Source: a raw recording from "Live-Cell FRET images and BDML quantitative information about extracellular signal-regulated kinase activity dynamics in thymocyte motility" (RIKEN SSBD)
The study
Two-photon time-lapse imaging of T-lineage cells from Lck-EKAREV-NLS mice, which carry a nuclear ERK FRET biosensor, in a lymph node of a living mouse, an explanted thymic lobe and thymic slices.

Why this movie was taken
It is one of several overlay recordings of sorted double-positive, CD4 or CD8 thymocytes, with or without MEK inhibition; inhibitor and control recordings have different dates. Here CD4/CD8 double-positive cells were pretreated with U0126 (10 µM, 15 min), seeded onto a living, unlabelled C57BL/6 thymic slice and imaged in the cortex within 5 h. Green is CFP + FRET, magenta red-channel autofluorescence, blue probably collagen second harmonic (channels inferred). Labelled cells are few, possibly dim, smooth green discs about 5-7 µm across. White or magenta bodies (dendritic cells according to the paper) and green specks or granular clusters are inferred host autofluorescence. Colour and brightness do not report ERK activity. Single panel, 145 µm wide, 840 nm excitation; 40 frames about 32.9 s apart, 0 to 21.4 min. Maximum projection of 10 planes 3 µm apart, so cells can enter or leave in depth; tissue and focus drift are uncorrected; the brightest bodies are clipped.

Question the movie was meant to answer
How, if at all, do MEK inhibitor-pretreated double-positive thymocytes move in the thymic cortex?

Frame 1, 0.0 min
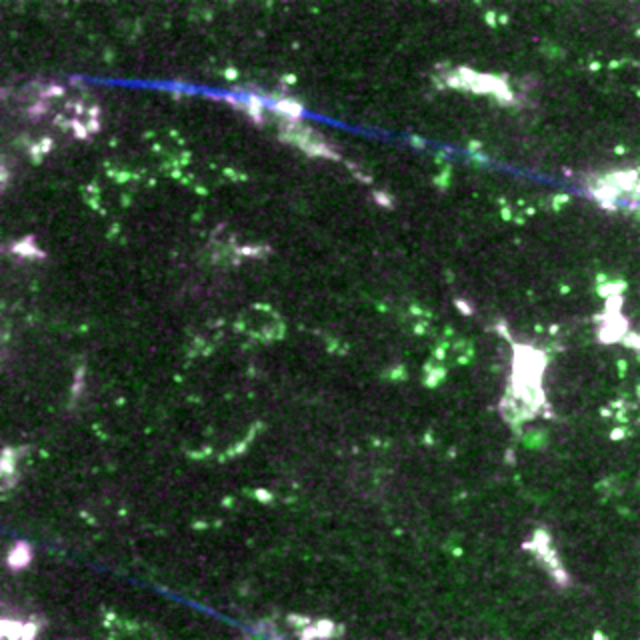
The system is the thymic cortex, where double-positive thymocytes crawl through densely packed neighbours and sample self-peptide–MHC on epithelial and dendritic cells. In other work they wander in a slow, random-walk-like way, and T-cell receptor engagement activates the Ras–MEK–ERK pathway and can slow or arrest them. U0126 blocks MEK1/2, so these cells should have entered the slice with ERK activation suppressed; whether that block persists hours later is not shown here. The movie probes how such cells move, and only a matched control could attribute their behaviour to MEK.

At the start, donor cells are sparse. The only clear candidate is a smooth disc about 5–6 µm across at the lower end of a large, branched host cell. A fainter, uneven patch near an elongated host cell beyond the long collagen strand could be another nucleus, but could equally be host granules. Because the biosensor is nuclear, each disc marks a nucleus, leaving the surrounding cytoplasm and any leading edge unseen. The branched, intensely autofluorescent bodies are probably dendritic cells or macrophages, and the granules ringing dark centres are probably lysosomes or lipofuscin in host phagocytes or stroma. Unlabelled thymocytes probably fill much of the dark space. The disc's closeness to the host cell could be contact or mere overlap in depth, and a single frame cannot show motion.

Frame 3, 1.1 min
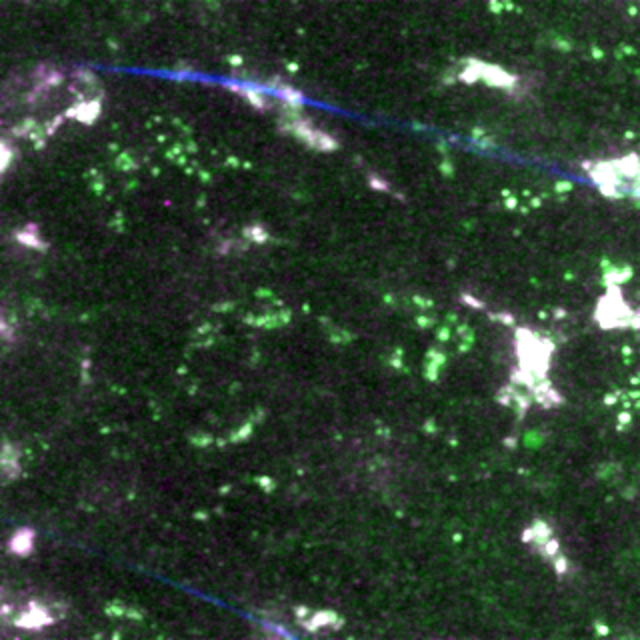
The bright double-positive thymocyte is probably crawling slowly. Nearby host granules and the collagen strand all shift together by about 2.5 µm, which is tissue drift, yet the nucleus holds its place in the field. Relative to that tissue it has therefore moved roughly 2.5 µm in 1.1 min, away from the lower end of the branched host cell, with similar displacement in each half-minute. That is slow beside the 6–8 µm/min reported for thymocytes before positive selection (PMC4528182), but two steps cannot show persistence, and shear between depths could contribute. The widening gap favours a brief encounter or chance proximity over a stable contact. The fainter candidate is too indistinct to track.

The host cells remodel meanwhile. The branched cell splays its lower end into short processes, and its upper process nearly joins a small neighbouring body; in the phagocyte-like cell beside the brighter end of the collagen strand, the bright granules that ringed a dark centre gather into a compact mass. Such cytoskeletal and vesicle activity suggests the slice is still alive. Nothing here identifies an effect of MEK inhibition.

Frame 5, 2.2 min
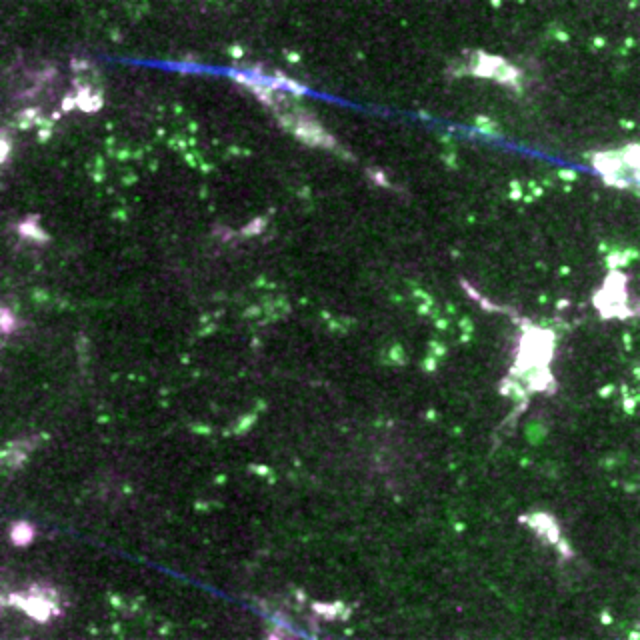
The double-positive thymocyte has slowed. Its nucleus moves only about 1 µm relative to nearby host granules, which keep drifting together by 2–3 µm, compared with roughly 2.5 µm in the previous interval. The direction is still away from the branched host cell's body, but a step this small is near the measurement limit. The nucleus also looks dimmer by the end, perhaps because the cell is moving in depth; this says nothing about ERK. A pause would fit the stop-and-go crawling of cortical thymocytes elsewhere, and cannot be assigned to MEK inhibition.

The branched host cell is more active. Its splayed lower end becomes more compact. The knobbed process that already lay beside the thymocyte looks shorter at 1.6 min and by 2.2 min is a thin, continuous strand reaching roughly 12–14 µm beyond the body, past the thymocyte's side. This suggests actin-driven probing by a dendritic cell or macrophage, though contact is unresolved. Its upper process now looks continuous with the small neighbouring body, so that body was probably part of the same process. The elongated cell beside the collagen likewise shows a longer taper, through extension or a change in depth.

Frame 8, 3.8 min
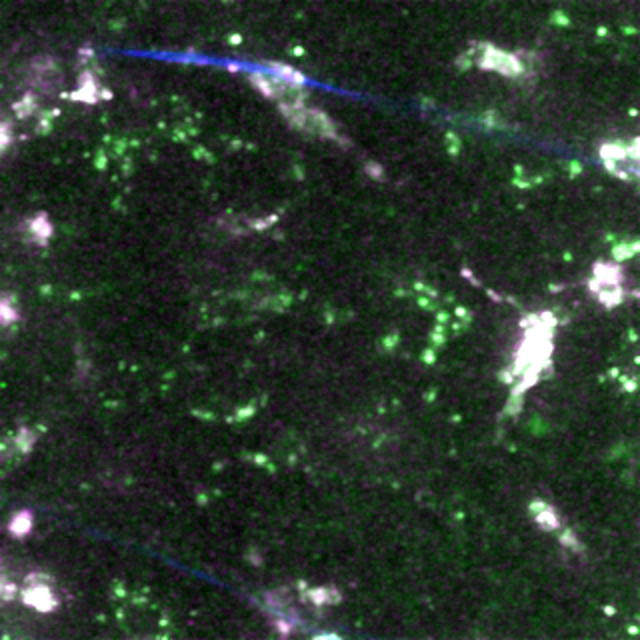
The double-positive thymocyte remains almost paused. Its nucleus edges farther from the branched host cell's body, then partly back, ending within about 1 µm of its starting position relative to nearby granules that drift together by about 2 µm. The pause begun earlier therefore continues, though a rounded nucleus alone cannot show whether the cell is still probing. It fades again as the far part of the collagen strand also dims, so a depth shift is likely. A faint, uneven patch roughly 20 µm away has been there since the start and drifts with the tissue, as does the patch beyond the collagen, which now resolves into granules. Both are therefore probably host autofluorescence, leaving one donor cell that can be followed.

The branched host cell draws its splayed lower end into a narrower body with a thicker process beside the thymocyte, probably by reorganising actin. Its upper process becomes beaded, perhaps as cytoplasm or vesicles bunch along it. An adjacent host cell opens a dark centre, possibly a vacuole or nucleus. A granule cluster below the dimmer end of the collagen opens into an arc, while the phagocyte-like cell at the brighter end keeps its gathered mass and puts out small knobs.

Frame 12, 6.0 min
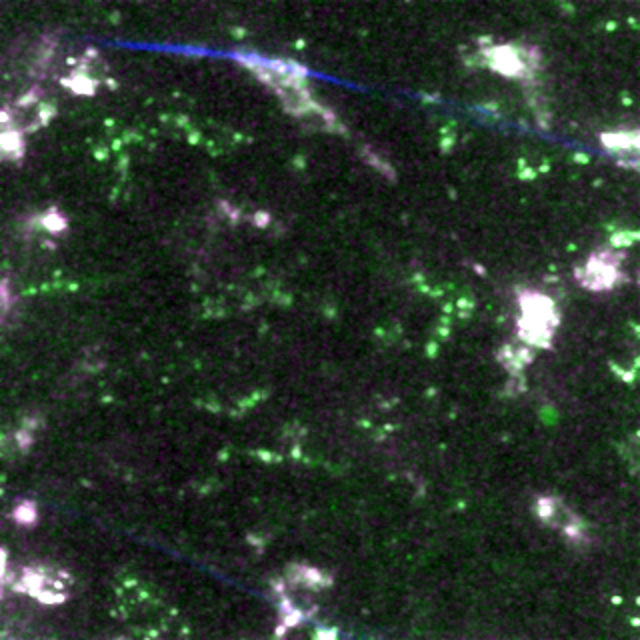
The double-positive thymocyte has stopped idling and makes a short back-and-forth move. Relative to the drifting host granules, its nucleus travels about 3 µm farther from the branched host cell until 4.9 min, then reverses and recovers nearly all of that distance by 6.0 min, ending about 2 µm to the side. The cell is thus motile but has little net displacement, as expected of local, non-directional wandering, although shear between depths could inflate the steps. The nucleus also sharpens and brightens, probably from a depth change. Without a control, this cannot be assigned to MEK inhibition.

The gap to the branched cell widens mainly because the host withdraws: its process beside the thymocyte shortens by about 4 µm, its body rounds up, and its lower end becomes a granular lobe. Its upper process also thins and shortens, consistent with actomyosin-driven retraction. Meanwhile, the elongated cell on the collagen stretches its tip into a longer, more continuous process, so host remodelling is local to each cell.

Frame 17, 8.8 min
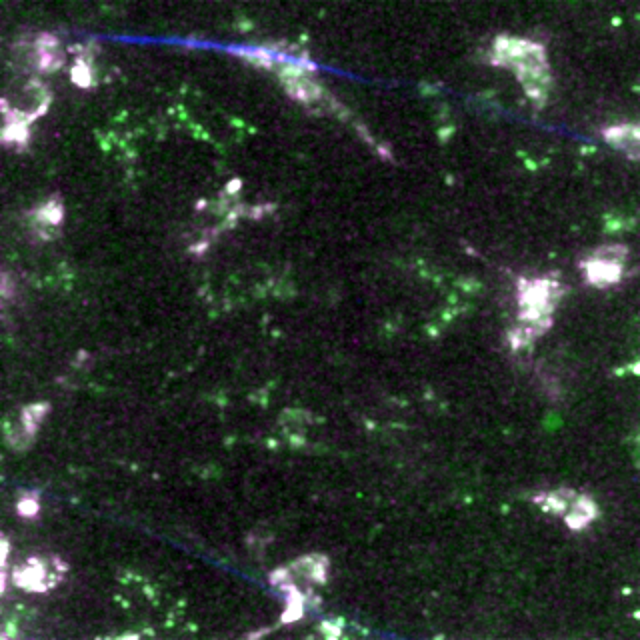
The double-positive thymocyte again alternates between idling and moving. Relative to the drifting granules, its nucleus stays within about 1 µm until 7.7 min, then moves about 3–4 µm farther from the branched host cell's body by 8.8 min. That is the same outward path it had just retraced, so a local stop-and-go walk still fits, with modest speed in bursts and little net displacement. The branched cell pulls up its granular lower lobe. Between that lobe and the thymocyte lies a dim, diffuse tract of host autofluorescence, close to the nucleus for part of the interval and separated from it by 8.8 min. It could be a thin process of the branched cell or another host cell below the sharp planes, so contact is unresolved. No MEK effect can be inferred.

Elsewhere, a host cell that began as two small bodies progressively spreads several arms, probably a dendritic cell or macrophage extending processes, though part of it may be entering the imaged depth. The host cell above the collagen's far end redistributes its contents from a compact body into a thick, curved arm, and two neighbouring bodies beyond the thymocyte join around a dark centre, suggesting a single cell.

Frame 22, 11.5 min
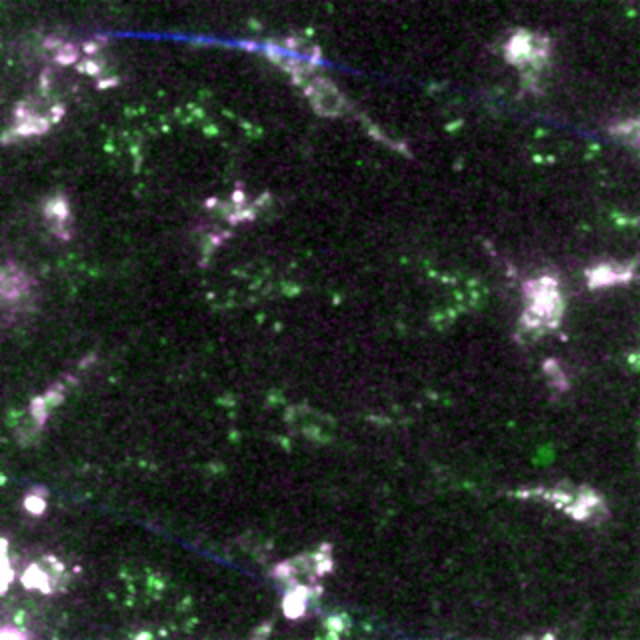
The double-positive thymocyte makes its longest clear run so far. Relative to the drifting granules, its nucleus travels about 8–9 µm farther from the branched host cell in 2.7 min. It hardly moves at first, covers most of the distance between 9.3 and 10.4 min, then slows. This stop-and-go movement now yields real net displacement, so "little net displacement" no longer describes this cell. The nucleus fades midway and returns, so it probably also changed depth. A MEK-independent motor response is possible, but one pretreated cell without a control cannot establish it.

The dim host tract does not follow the thymocyte. By 9.9 min it is a brighter, elongated body separate from the branched cell, either pinched off from it or coming into the imaged depth, so sustained contact is unlikely. The thymocyte instead approaches another host cell, which extends a beaded process several µm to one side of its path; contact is unresolved. Elsewhere, one host sends out a long oblique arm, while the thick curved arm above the collagen gathers back into a compact body, showing reversible, cell-by-cell remodelling.

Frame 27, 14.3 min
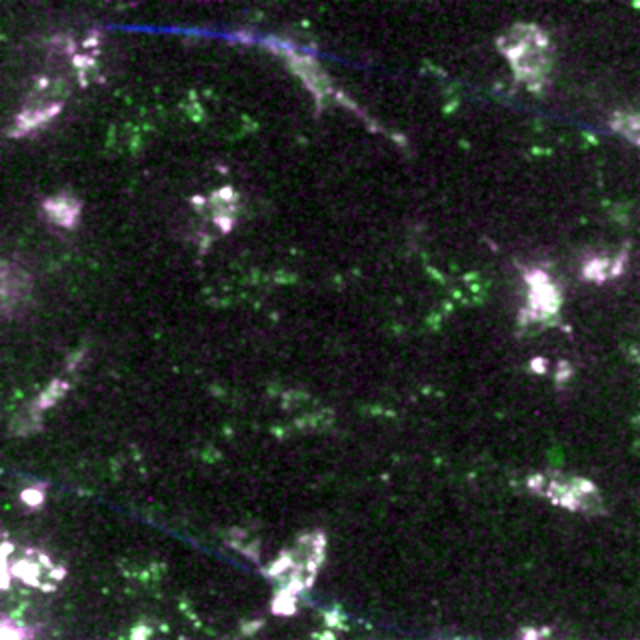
The double-positive thymocyte drops back into a slow phase after its run. Relative to the drifting host tissue, its nucleus makes almost no net movement until 12.6 min, then creeps about 1–1.5 µm each half-minute, mostly sideways, for a net 3–4 µm by 14.3 min. It keeps the gain from its earlier run, so stop-and-go crawling still fits. The nucleus is also dimmer, so some of its movement may be in depth.

The thymocyte now lies almost beside the next host cell, which meanwhile pulls in its beaded process by about 4–5 µm and becomes a compact oval. Closeness comes from both cells, but touching is unresolved, so TCR-driven arrest is only a guess; the slow creep also argues against a full stop. A MEK effect cannot be judged.

The many-armed host cell likewise reverses its spreading and draws into a granular body with short stubs, probably through actomyosin contraction. The compact cell beside the collagen's far end instead broadens around dark spaces. The small body below the branched cell becomes two, by splitting or by another entering the imaged depth.

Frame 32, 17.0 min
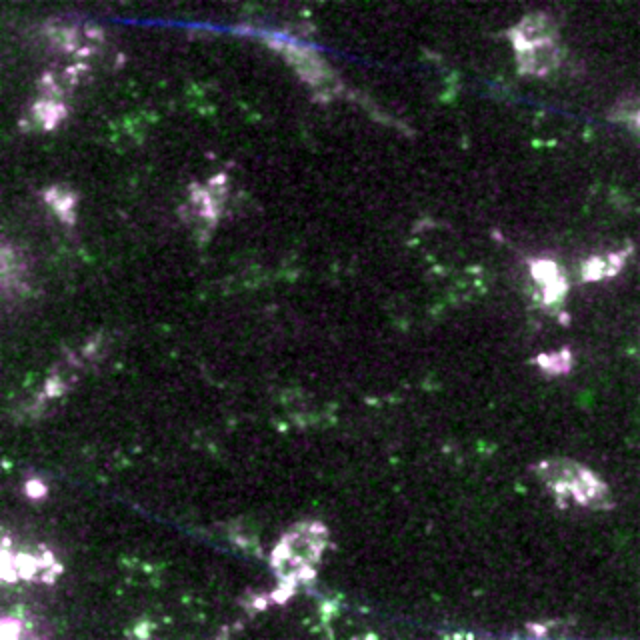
The double-positive thymocyte leaves its slow phase and makes its fastest run yet. Relative to the drifting host tissue, its nucleus shifts only about 1 µm net until 15.4 min, then speeds up, covering nearly 6 µm in the last half-minute. Its net shift of about 13 µm (nearly 5 µm/min) turns back roughly toward the branched host cell, along a path to one side of its outward one. The turn suggests repolarised actin, although the leading edge is unseen. It opens a wide gap from the oval host cell, so any encounter was brief, which weakens the guess of a stable TCR-driven arrest. This pretreated cell can still crawl in bursts; whether MEK remained blocked, or changes its speed, is unknown.

The two bodies below the branched cell join as an arc, then compact, so they were probably one hollow structure rather than a lasting split. The branched cell keeps a thin, knob-tipped process. The host cell on the lower collagen becomes continuous with a piece that lay just beyond it, giving a beaded process of at least 15 µm, by growth or by the gap coming into the imaged depth.

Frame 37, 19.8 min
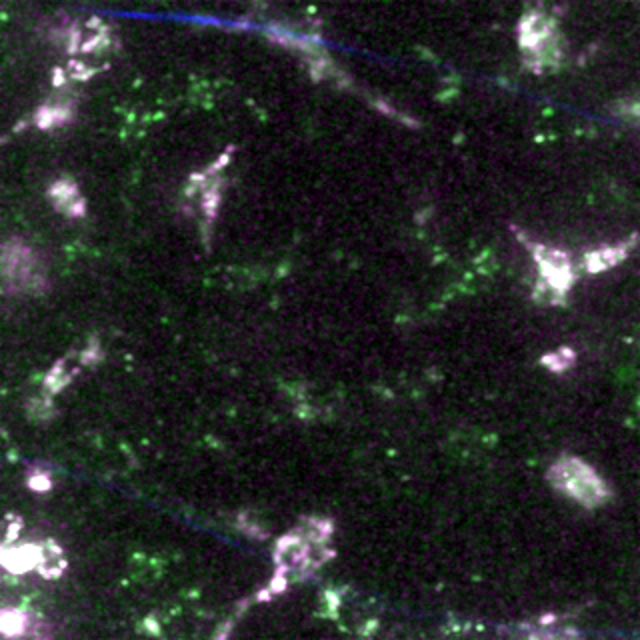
The double-positive thymocyte followed so far ends its fast run abruptly and then probably sinks out of focus. At 17.6 min its nucleus is still visible but dimmer and has moved only about 1 µm. After that only a broad, faint patch remains, shifting outward by about 5 µm per minute to lie beyond the small compact host body at 19.8 min. It could be the same nucleus, defocused, but is too indistinct to be sure.

A second, smooth nucleus becomes clear beyond the oval host cell at 17.6 min, while the first is still visible, so it is another cell. Relative to host tissue it moves about 8 µm in half a minute, then about 4 µm per frame while curving sideways toward the border of the imaged field. It is gone by 19.8 min, and its course would have carried it out sideways, though a depth change is possible. Inhibitor-pretreated cells can therefore migrate quickly and turn, but short visible tracks favour movers and no control is shown.

The many-armed host cell re-extends a beaded process and a tapering tail, so its contraction was reversible. The branched cell absorbs its lower knob, thickens the base of its thin process, and from about 17.6 min is linked to the neighbouring host cell by a narrow bridge, through contact or overlap in depth. The oval cell's granular interior becomes more uniform.

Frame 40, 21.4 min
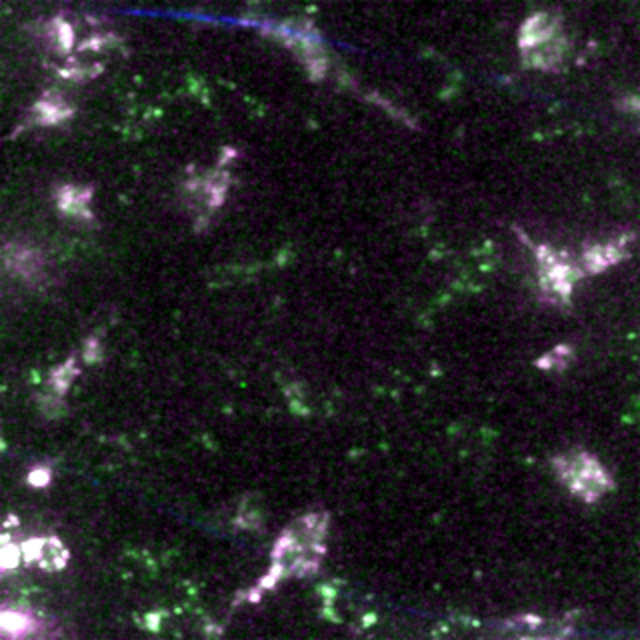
No double-positive thymocyte can be followed now, so the movie ends without new motility data. Neither nucleus reappears as a clear smooth disc. The faint patch past the small compact host body persists to about 20.9 min at the border of the imaged field, and is gone by 21.4 min. If it was the first cell, that cell may have left sideways as well as in depth. Inhibitor-pretreated cells can therefore pause, run and turn, but two incomplete tracks cannot give a typical speed or a MEK effect.

The host cells stay active. The many-armed cell shortens its tail by about 4–5 µm, mostly in the first half-minute, probably by actomyosin contraction, so its re-extension was brief. The cell on the lower collagen strand keeps its beaded process, but the far part thins and dims; this may be retraction, although the strand fades too, so depth contributes. The small body below the branched cell opens into two lobes again, and the oval cell becomes coarsely granular again, so its earlier uniformity was transient.

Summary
In the thymic cortex, double-positive thymocytes crawl among stromal cells and phagocytes, sampling self-peptide–MHC. In other work, T-cell receptor signalling through MEK–ERK can slow them. Here donor cells had been pretreated with a MEK inhibitor, and only their nuclei are visible. Relative to the drifting tissue, the main thymocyte left the branched host cell by about 2.5 µm in the first minute and nearly paused until 3.8 min. It shuttled about 3 µm out and back by 6.0 min, then went out again by 8.8 min. It ran 8–9 µm by 11.5 min, slowed beside an oval host cell, then turned and ran back about 13 µm by 17.0 min. It then stopped abruptly and faded, probably in depth. A second donor cell moved up to about 8 µm in half a minute and was last seen at 19.2 min close to the border of the field, which it probably left sideways. Autofluorescent host cells, probably dendritic cells or macrophages, extended and retracted processes throughout, which suggests that the slice stayed alive.

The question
Partly answered. Pretreated double-positive thymocytes can move: the main cell paused (2.2–3.8 min), shuttled (4.4–8.8 min), ran (9.3–10.4 min) and reversed (15.4–17.0 min), ending roughly 11–13 µm from its start after a path of about 40 µm. This is stop-and-go, non-directional crawling at about 2.4 µm/min in projection, slower than the 6–8 µm/min reported before positive selection (PMC4528182), though movement in depth is not counted. The second cell shows that faster migration is possible. Continuous MEK activity may therefore be dispensable for crawling, but the frames do not show that inhibition lasted. A labelled nucleus in an untreated cortical recording also ran (about 9 µm in 1.3 min), and one probably the same later lingered, so stop-and-go movement is not itself a sign of inhibition. That recording differs in date and depth sampling. Two incomplete tracks and no matched control cannot show whether inhibition speeds, slows or leaves movement unchanged.

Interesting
1. The thymocyte slowed beside the oval host cell (11.5–14.3 min), then turned and sped away. This could be brief antigen sampling without the lasting arrest that strong negative-selecting ligands cause (PMC3660248), or coincidence. Confidence is low because contact is unresolved. Membrane-labelled donor and host cells, calcium imaging and MHC-deficient slices would test it.

2. Host cells remodelled reversibly and independently: the many-armed cell spread by 8.8 min, contracted by 14.3 min and partly re-extended by 19.8 min. This could be surveillance or clearance of dying thymocytes. I am fairly sure of the shape changes, less of their cause. CD11c and macrophage reporters, apoptotic-cell dyes and actin inhibitors in full three-dimensional stacks would help.

3. The branched cell withdrew its lower process, and a separate body lay below it from 9.9 min, while from about 17.6 min a narrow bridge linked its main body to the neighbouring host cell. This could mean shed cytoplasm and host–host contact, or another cell entering the imaged depth and overlap. Confidence is low. Sparse membrane labelling and a photoactivatable cytoplasmic protein would distinguish these.

